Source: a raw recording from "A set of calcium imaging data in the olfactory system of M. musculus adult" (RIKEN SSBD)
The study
Two-photon GCaMP imaging of olfactory sensory neurons and of mitral/tufted cell dendrites in living adult mice under controlled nasal airflow. Across the collection, airflow rate, odor, dilution and periodic versus continuous airflow are varied.

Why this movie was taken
It is one trial of a concentration series, not selected for its content. The mouse is tracheotomized and artificially sniffing, one cycle per 0.6 s (inferred). GCaMP3 reports calcium in the olfactory bulb, in mitral/tufted cells (dendrites in glomeruli, inferred). The odor is a mixture containing benzaldehyde, 1:2700 (from the label 'Bzmix2700'; proportions unknown). Odor onset is not recorded; about 55 s is inferred from sampled trials of the series; offset is not given. Both panels show the same 509 x 24 µm strip. Top: fluorescence. Bottom: dF/F against the 48-53 s mean; black no change, red +30%, yellow +80%, white +150% or more, blue -25%, cyan -50%. There are 207 frames, 0.106 s apart, each the mean of 3 scans, covering 48.0-69.8 s of a 73 s recording. The dF/F is blurred (4 µm) and detector offset is not subtracted. There is no motion or bleaching correction, so movement or drift can appear as dF/F change. Strong responses can clip.

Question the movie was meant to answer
Does calcium in this strip change around odor presentation at this dilution, and if so where, when, in which direction, and with any relation to the sniff cycle?

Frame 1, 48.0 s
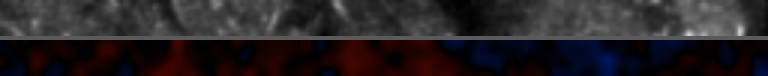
The strip crosses the surface of the olfactory bulb, where mitral and tufted cells probably spread the apical dendrite tufts that fill glomeruli. In the mouse bulb generally, each glomerulus collects axons from sensory neurons expressing one odorant receptor; their glutamate depolarizes the tufts, calcium enters, and GCaMP3 brightens. Periglomerular and short-axon cells restrain this drive, so an odor can excite some glomeruli and suppress others. Because the tracheotomy separates breathing from nasal airflow, the artificial sniff sets when odorant, and the mechanical stimulus of air itself, reaches the epithelium. The trial asks which tufts respond to this dilute mixture, and whether they follow the 0.6 s cycle.

For now the dendrites are at rest, about 7 s before the inferred odor onset. Resting GCaMP3 shows textured neuropil with a few brighter processes, divided by a dark gap that is probably a vessel or a space between glomeruli. Calcium sits close to baseline: tissue on the longer side of the gap is weakly above its mean, and the neuropil just beyond it weakly below. These faint patches could be spontaneous or airflow-driven activity, but noise or slight tissue movement would look the same, and one frame cannot reveal sniff locking.

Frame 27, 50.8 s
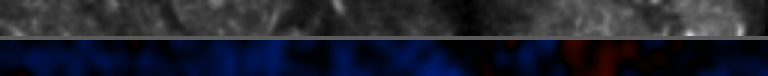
The dendrites stay at rest, but their baseline is rhythmic: across the longer side of the dark gap, GCaMP3 signal rises and falls together about every 0.6 s, by roughly a tenth, with lows near 48.4, 49.0, 49.6, 50.2 and 50.8 s. Neuropil beyond the gap swings about half as much as its neighbor on the near side and lags by nearly 0.1 s, so it is still close to its mean at 50.8 s. The first frame's pattern was therefore a passing phase, not a stable regional difference.

This matches the inferred sniff period. Airflow is probably driving sensory neurons mechanically, and through them the tufts, before any odor; sniff-locked calcium without odor is known in mouse sensory axons and mitral/tufted cells (PMC7378796). Fine processes dim in place during the lows without shifting sideways, and the lag is not what one shared movement would give, although small pulsation through the focal plane could still contribute. An odor response must exceed this range or outlast a cycle.

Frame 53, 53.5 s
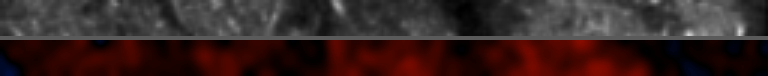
The dendrites are still in their pre-odor state, and every 0.6 s cycle looks much like the last: on the longer side GCaMP3 signal crests near 51.1, 51.7, 52.2, 52.9 and 53.5 s, with lows between. The swing is about a tenth either way where it is strongest, next to the gap, so this is no odor response, and it precedes the inferred onset.

So regular a rhythm strengthens the case for airflow drive. Neuropil beyond the gap keeps its own timing, cresting just under 0.1 s after the longer side, and its crests vary more: one barely reaches the mean at 52.3 s, while the newest is already at +10% by 53.5 s. The bright patch at the far end swings only a few percent. Such differences suit glomeruli with different airflow sensitivity and latency, and argue against uniform illumination flicker. Processes still soften during the low, so some tissue pulsation remains possible.

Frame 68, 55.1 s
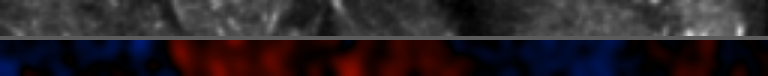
The tufts keep their pre-odor rhythm until 55.0 s, with a first hint of odor drive only in the last tenth of a second. On the longer side GCaMP3 is high at 53.5, 54.1 and 54.7 s and low at 53.8, 54.4 and 55.0 s. Each fall takes only about 0.3 s, but that does not exclude calcium: GCaMP3 fell by half in about 0.2 s after short spike trains in cortical neurons (PMC3465963). Neuropil beyond the gap makes one larger crest, about +13% at 53.6 s, then returns to its usual swing; with no lasting rise, this looks spontaneous or airflow-driven.

At 55.1 s the longer side splits. The rounded neuropil inside a dark curved border, probably a glomerulus edge, jumps from -9% to +8%, and the neuropil next to the gap from -13% to +6%, steeper steps than in any earlier cycle. Tissue on the border's outer side stays below its mean. This could be the start of selective excitation, but only persistence would show odor drive.

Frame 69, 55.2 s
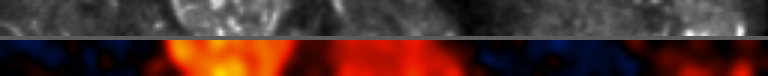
The odor response has probably begun: tufts in two separate glomeruli are taking up calcium together, close to the inferred onset. Within one 0.1 s frame, GCaMP3 in the rounded neuropil inside the dark curved border climbs from about +8% to +50%, with patches near +70%. The neuropil between it and the gap reaches about +25-30%, and the darker tissue separating the two changes little. This is several times the earlier swing, and the processes brighten in place, so tissue motion is a poor explanation. The steep step at 55.1 s now looks like the foot of this rise.

So steep and shared a rise suggests that one inhalation delivered odorant and sensory axons fired nearly synchronously onto both sets of tufts. The stronger glomerulus may carry a receptor more sensitive to the mixture. Neuropil on its other side and just beyond the gap stays near or slightly below baseline, so the drive is selective; the far end rises only weakly. One rise cannot show sniff locking.

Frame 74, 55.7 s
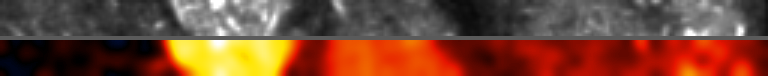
The odor response is now sustained and has drawn in a third group of tufts. GCaMP3 in the rounded glomerulus reaches about +80% by 55.3 s, sags to about +70% at 55.5 s, then climbs to roughly +95% or more. The neuropil beside it follows the same course at about +25-40%. Because calcium stays high through the sag, this is no passing swing; the second rise probably reflects the next inhalation topping up calcium not yet cleared.

At the far end, a few bright processes lead, and between 55.5 and 55.6 s the surrounding patch rises to about +30%. These tufts may need more odorant, or slower receptor input. Neuropil just beyond the gap is up only 10-20%.

Neuropil on the rounded glomerulus's outer side behaves differently: its usual crest near 55.3 s fails to come, and it lies at -2 to -7% until 55.6 s. That could be early inhibition from the strongly driven glomeruli cancelling its airflow response, though one missed crest is thin evidence.

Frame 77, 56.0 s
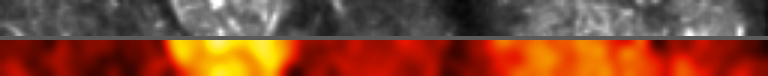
The odor response has spread to two further groups of tufts, with different timing. Neuropil just beyond the gap jumps from about +18% to +41% within one frame, reaches roughly +50% by 55.9-56.0 s and largely holds, as its meshwork of fine processes brightens in place. This strong rise begins about 0.6 s after the first one elsewhere, so these tufts probably needed a second inhalation, through a less sensitive receptor or slower release from local inhibition. They also lag the rounded glomerulus's second rise by about 0.1 s, suggesting a longer latency within the sniff.

Neuropil on the rounded glomerulus's outer side joins too, climbing from below baseline to about +15%, more than twice its pre-odor crests. It was held low during the first odor inhalation, so it may receive weak excitation that inhibition first masked.

Meanwhile the neuropil on the near side of the gap falls from about +40% to +23%, and the rounded glomerulus sags to about +75% at 56.0 s, near the next low expected from a 0.6 s cycle. Because the groups diverge, shared movement cannot explain these changes; inhibition could add to the falls.

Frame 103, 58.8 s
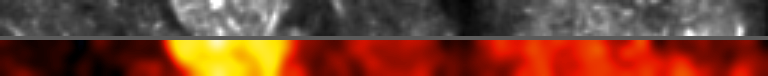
The odor response persists, with each glomerulus cycling at the sniff period but differing in timing and endurance. Calcium in the rounded glomerulus crests near +93% at 56.5 and 57.0 s and about +80-85% thereafter, with troughs slipping from +61% to about +50%. This swing is twice its pre-odor size, as if each inhalation tops up calcium that never fully clears. Its crests, and the neighbor's, now come about 0.08 s earlier in the cycle, consistent with stronger drive bringing tufts to threshold sooner; odor-evoked phase advance is known in mitral cells (PMC7378796).

Tufts just beyond the gap swing between about +20% and +50%, cresting some 0.14 s after the rounded glomerulus with no advance. This supports a later sniff phase, probably from slower receptor input or local inhibition, and argues against shared movement.

Neuropil on the near side of the gap keeps its swing, but its cycle average falls from nearly +30% to about +14%; the far end weakens less. The outer-side neuropil crests at +21% at 56.6 s, then sinks to about +6%. Receptor adaptation or growing inhibition could cause these fades.

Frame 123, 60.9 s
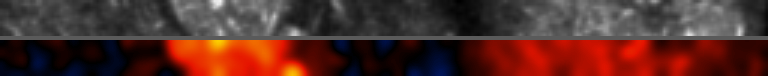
The odor response continues but weakens slowly from cycle to cycle. In the rounded glomerulus GCaMP3 crests slip from about +80% at 58.8 s to +74% at 60.6 s, and troughs from about +45% at 59.1 s to +40% at 60.9 s, the lowest since the response became established. Tufts beyond the gap crest near 59.5, 60.2 and 60.7 s, about 0.1-0.2 s later in the cycle, which supports the slower latency proposed earlier.

Neuropil between the rounded glomerulus and the gap returns almost to baseline in each trough, and its crests shrink from about +20% to +15%. The outer-side neuropil has sunk to within a few percent of baseline. These fades suggest receptor adaptation, inhibition or less odorant.

A small body at the rounded glomerulus's edge follows another course: its signal builds steadily from about +35% to +60-65%, with little or no sniff swing. Structures around it hold their place, so drift is a poor explanation. It may be a juxtaglomerular cell accumulating calcium over many inhalations; most odor-responsive cells of this kind lie within 20 µm of their glomerulus (PMC3578271).

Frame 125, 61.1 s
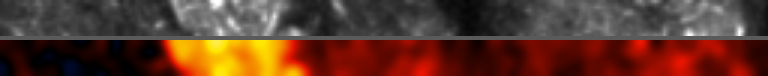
A new inhalation is probably re-exciting the rounded glomerulus and its neighbor together, while tufts beyond the gap are still in the falling part of their cycle. GCaMP3 in the rounded glomerulus climbs from about +40% to +47% at 61.0 s, then steeply to +65-70% at 61.1 s, and its processes brighten in place. Neuropil between it and the gap goes from baseline to about +15-20%. Just beyond the gap, calcium instead falls from about +22% to +12%, while the far end rises slightly to about +20%. Opposite changes at the same time strengthen the case for different sniff phases over shared movement.

The rise comes about ten 0.6 s cycles after the first. So the deep trough at 60.9 s did not mean input was failing: receptor drive still reaches these tufts quickly. The small edge body holds near +60-65% without a matching rise, so its calcium is not set by the single inhalation.

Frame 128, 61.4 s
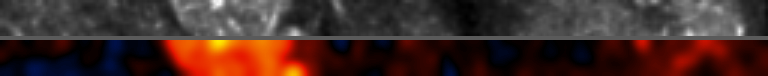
The latest inhalation's boost is brief, and all the responding tufts now lose calcium signal together. The rounded glomerulus crests near +68% at 61.2 s, then falls to about +57% and +43% by 61.4 s, back to its trough level only 0.5 s after the last one. Neuropil between it and the gap drops from about +16% to near baseline, and the far end weakens to about +13%.

Tufts just beyond the gap do not rise after the rounded glomerulus, as their usual lag predicts for 61.3-61.4 s; they sink to baseline. Because they depend on a later part of each sniff, they would miss this cycle first if odorant ran out soon after 61.1 s. Adaptation, inhibition or a less sensitive receptor would look the same.

Tissue on the rounded glomerulus's outer side makes its ordinary small crest and falls slightly below baseline, as expected if the airflow cycle continues. The small edge body stays near +60%, again separate from the glomerulus.

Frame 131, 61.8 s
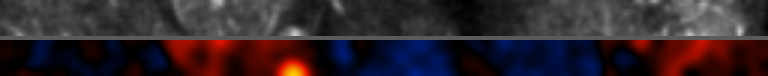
The odor drive has probably ended: the next inhalation brings no new calcium rise, and the rounded glomerulus's tufts keep clearing what they hold. On the 0.6 s cycle, the steep climb near 61.1 s should have recurred around 61.7 s. Instead GCaMP3 falls without a break, from about +43% to +27% at 61.5 s and +10% by 61.8 s, roughly halving every quarter second. So the collapse at 61.4 s looks less like another trough or adaptation than the start of decay after the last effective inhalation.

Airflow itself seems to go on, because tissue on the rounded glomerulus's outer side turns up again from -6% to about -1% by 61.8 s. Neuropil on both sides of the gap nevertheless sits near -10% and shows no crest, although before odor the near side was above its mean at this phase. Post-odor inhibition, or receptors left less responsive to air, could explain that missing response.

The far end holds near +12%, suggesting slower clearance or lingering input. The small edge body stays near +60% as the glomerulus empties, so its calcium outlasts the drive.

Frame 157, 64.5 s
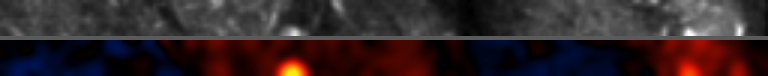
The odor response is over in the rounded glomerulus, whose tufts return to slightly below baseline by 62.2 s; no strong peak follows, which supports odor offset. Its neighbor on the near side of the gap skips a crest and sinks to -25% at 62.2 s, deeper than any pre-odor low, then climbs within 0.2 s to +8%. This suggests brief post-odor suppression ended by a renewed inhalation response. Each later cycle then rides higher: crests reach +17%, +22% and +25% by 64.2 s in the neighbor and about +20% in the rounded glomerulus, perhaps a rebound after inhibition.

Tufts beyond the gap stay near -10% and lose their swing almost completely until 63.5 s, while tissue elsewhere keeps cycling; small late-phase crests return at 63.8 and 64.3 s. A local loss like this fits lasting suppression, and it makes shared movement an unlikely source of the rhythm.

The far end stays near +15-20%, its bright bodies brightening again to about +50%. The small edge body climbs to about +85-90% at 63.9 s before easing to +70%; since structures keep their positions, lasting calcium is likelier than drift.

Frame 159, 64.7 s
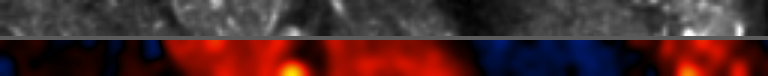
A fresh inhalation is probably exciting the rounded glomerulus and its neighbor on the near side of the gap, as in the cycles just before. GCaMP3 rises in both from about +6% at 64.5 s to just over +20% at 64.7 s, most steeply in the last 0.1 s. The timing is about six 0.6 s cycles after the climb at 61.1 s, so the phase is close to the odor-evoked rises, and the weakening at 64.5 s was just a trough. The level exceeds pre-odor crests because the whole cycle has been lifted, not because the swing has grown.

The two sets of tufts now rise almost equally, whereas during odor the rounded glomerulus was far stronger. That favors airflow drive on top of a raised baseline, perhaps a rebound from inhibition, over lingering odorant alone. The outer-side tissue makes its usual smaller swing, while tufts beyond the gap stay near -8%, in the low part of their later cycle, so shared movement is a poor explanation. The small edge body dims to about +65%, again uncoupled.

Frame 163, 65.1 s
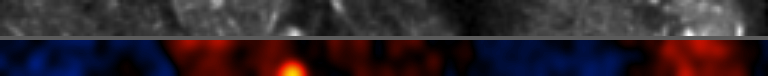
The rounded glomerulus and its neighbor lose their latest boost almost as quickly as they gained it. GCaMP3 peaks near +25% in both at 64.8 s, then falls by 65.1 s to about +10% in the rounded glomerulus and +5% in its neighbor. This low comes 0.6 s after the one at 64.5 s, so the swing belongs to the cycle rather than being a renewed odor response.

The fall takes about 0.3 s, no faster than the odor-driven calcium itself cleared after 61.4 s, so it need not be movement. Tissue on the rounded glomerulus's outer side slips to about -8% in the same fall, as it did before odor; it probably receives the same airflow, though a small shared movement cannot be excluded. Tufts beyond the gap crest at -2% at 65.0 s, while the others are already falling, then return to about -8%. Their later sniff phase has thus survived the odor, on a lowered baseline. The far end dips slightly and the small edge body stays near +60%.

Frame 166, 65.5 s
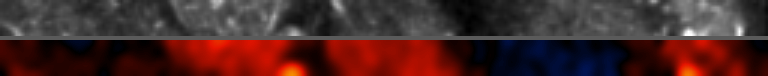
The cyclic rise returns in the rounded glomerulus and its neighbor, as it has in every recent cycle. GCaMP3 climbs over about 0.3 s, from roughly +10% and +5% at 65.1 s to about +20% in both at 65.5 s, slightly below the previous crest. This comes about 0.6 s after the last rise, as expected if each inhalation still drives these tufts after the odor response, probably through airflow on the sensory neurons.

Tissue on the rounded glomerulus's outer side climbs by nearly as much, from about -8% to +4%. The groups differ mainly in the level they ride on, so the raised level of the first two, rather than the swing, is what remains special; lingering calcium or released inhibition could hold it up. A small shared movement may add to the swing.

Tufts beyond the gap are still near -8 to -5%, consistent with their later crest. The small edge body slips to about +50% while its surroundings brighten, again uncoupled.

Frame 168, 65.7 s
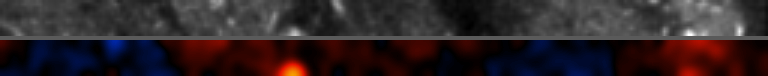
The rounded glomerulus and its neighbor enter the falling half of the cycle again, with no sign of renewed odor drive. GCaMP3 drops within 0.2 s from about +20% in both to about +7% and +4%, nearing the low due 0.6 s after the one at 65.1 s. Tissue on the rounded glomerulus's outer side falls by about as much, to -5%. The timing and size match the airflow swing before odor, and the processes fade without shifting sideways, so falling calcium is the likelier cause, with small movement through the focal plane still possible.

Tufts beyond the gap do the opposite: they crest at about -1% at 65.6 s while the others fall, then sink again. They did the same at 65.0 s and 64.3 s, so their later phase survives the odor although their baseline has not quite recovered. The far end weakens modestly; the small edge body holds near +50%, still uncoupled.

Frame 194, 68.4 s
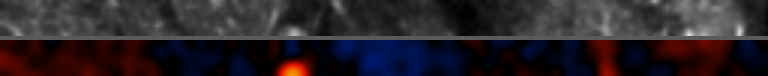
The rounded glomerulus and its neighbor lose the raised level they had held since about 63 s, while both keep cycling. In the neighbor, crests fall from +10% at 66.0 s to about -10% at 68.4 s and troughs from -10% to -23%; the rounded glomerulus slides less, with crests reaching only -2%. The swing stays as large as before, so airflow drive continues and it is the tonic level that sinks. Late inhibition or fading resting activity in these tufts could do this.

Tufts beyond the gap had already regained baseline by about 66 s, cycling a few percent to either side, so their suppression lasted some four to five seconds. There a single thin process stands out at about +10-15% by 68.4 s: probably a dendrite taking up calcium, though a slight focus change would look similar. The far end returns close to baseline.

Tissue on the rounded glomerulus's outer side stays level throughout, so bleaching is a poor explanation for the neighbor's decline; slow local tilt or drift is not excluded. The small edge body eases only to about +50%.

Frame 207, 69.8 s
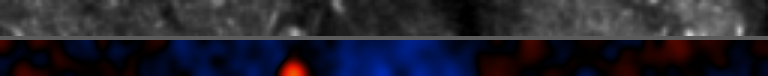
The dendrites end the recording near or below rest, without renewed odor drive, but the cyclic swing has not stopped. GCaMP3 in the rounded glomerulus and its neighbor falls to about -17% and -24% by 69.4 s, rises within 0.2 s to near baseline and roughly -5%, then sinks again at 69.8 s. The neighbor keeps its rhythm on a lower level. Tissue on the outer side shares the rise, from about -7% to +6%, as it did before odor, so airflow-driven input is the likeliest source, with small movement possibly added.

The thin process beyond the gap peaks at about +17% near 68.6 s and fades into its surroundings by 69.2 s, as brief dendritic calcium would, though a focus change would fit. The small edge body declines slowly to about +40%, still raised eight seconds after the odor response ended.

Across the trial, the clear odor effect is selective excitation from about 55.2 to 61.4 s, strongest in the rounded glomerulus and modulated at the sniff period. Brief suppression after it, seen as the neighbor's trough at 62.2 s and the lost swing beyond the gap, is probably real; the neighbor's late undershoot is less secure.

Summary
Sensory axons carrying one receptor type converge on each glomerulus and excite mitral/tufted tufts, while local interneurons restrain them. GCaMP3 brightens as calcium enters, so the strip shows which glomeruli an inhalation recruits. Before odor (48-55.0 s), calcium cycled every 0.6 s by about a tenth, probably driven by airflow. At about 55.2 s, the rounded glomerulus and its neighbor before the gap rose together, reaching about +95% and +40% by 55.7 s. The far end joined by 55.6 s, and tufts beyond the gap (to +50%) and on the rounded glomerulus's outer side (to +15-20%) by 55.9 s, after the second inhalation. The rounded glomerulus kept cycling with twice its pre-odor swing while the neighbor and outer side faded. A last steep rise came at 61.1 s; the next failed, suggesting odor offset. The neighbor then dipped to -25%, rebounded to about +25% and sank again, while tufts beyond the gap lost their swing for about two seconds.

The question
The movie largely answers it. Calcium clearly rises in selected glomeruli from about 55.2 to 61.4 s: 48.0 s shows rest, 55.7 s strong selective excitation, and 61.1 s its persistence. Onset matches the inferred odor time and similar onsets appear in two stronger companion trials, but without a recorded onset or blank-air control odor is not proven as the cause. The signal locks to a steady 0.6 s period before, during and after odor. No sniff signal was recorded, yet movement is a poor full explanation: structures hold their lateral position, regions differ in phase, and the swing stops beyond the gap while continuing elsewhere. Small axial movement may still contribute. The decreases just after odor (62.2 s) are fairly secure; the late one at 69.8 s could reflect slow drift.

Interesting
1. Tufts beyond the gap rose strongly about 0.6 s after the first glomeruli and crested about 0.14 s later in each cycle, while the first two glomeruli advanced by about 0.08 s during odor. A less sensitive receptor or stronger local inhibition could cause the lag. I am fairly sure of the timing, less of the cause; at 1:900 these tufts were still late but reached about +120%. Test: repeat trials with recorded airflow across dilutions, image receptor axons, and block GABA receptors.

2. After odor, tufts beyond the gap sat near -10% with almost no swing until 63.5 s, while the outer-side tissue kept cycling. The same local silence follows odor in both companion trials, so I am fairly sure it is physiological; inhibition or receptors left unresponsive to air could explain it. Test: compare axon and tuft calcium after odor offset, with and without GABA receptor block.

3. The small body at the rounded glomerulus's edge brightened slowly after odor onset to nearly +90% at 63.9 s, with little sniff swing, and was still raised at 69.8 s. It starts dim and brightens slowly after odor onset in the companion trials too, so a juxtaglomerular cell with slow, lasting calcium is likelier than drift. Test: volumetric imaging with a calcium-independent marker and varied odor durations.

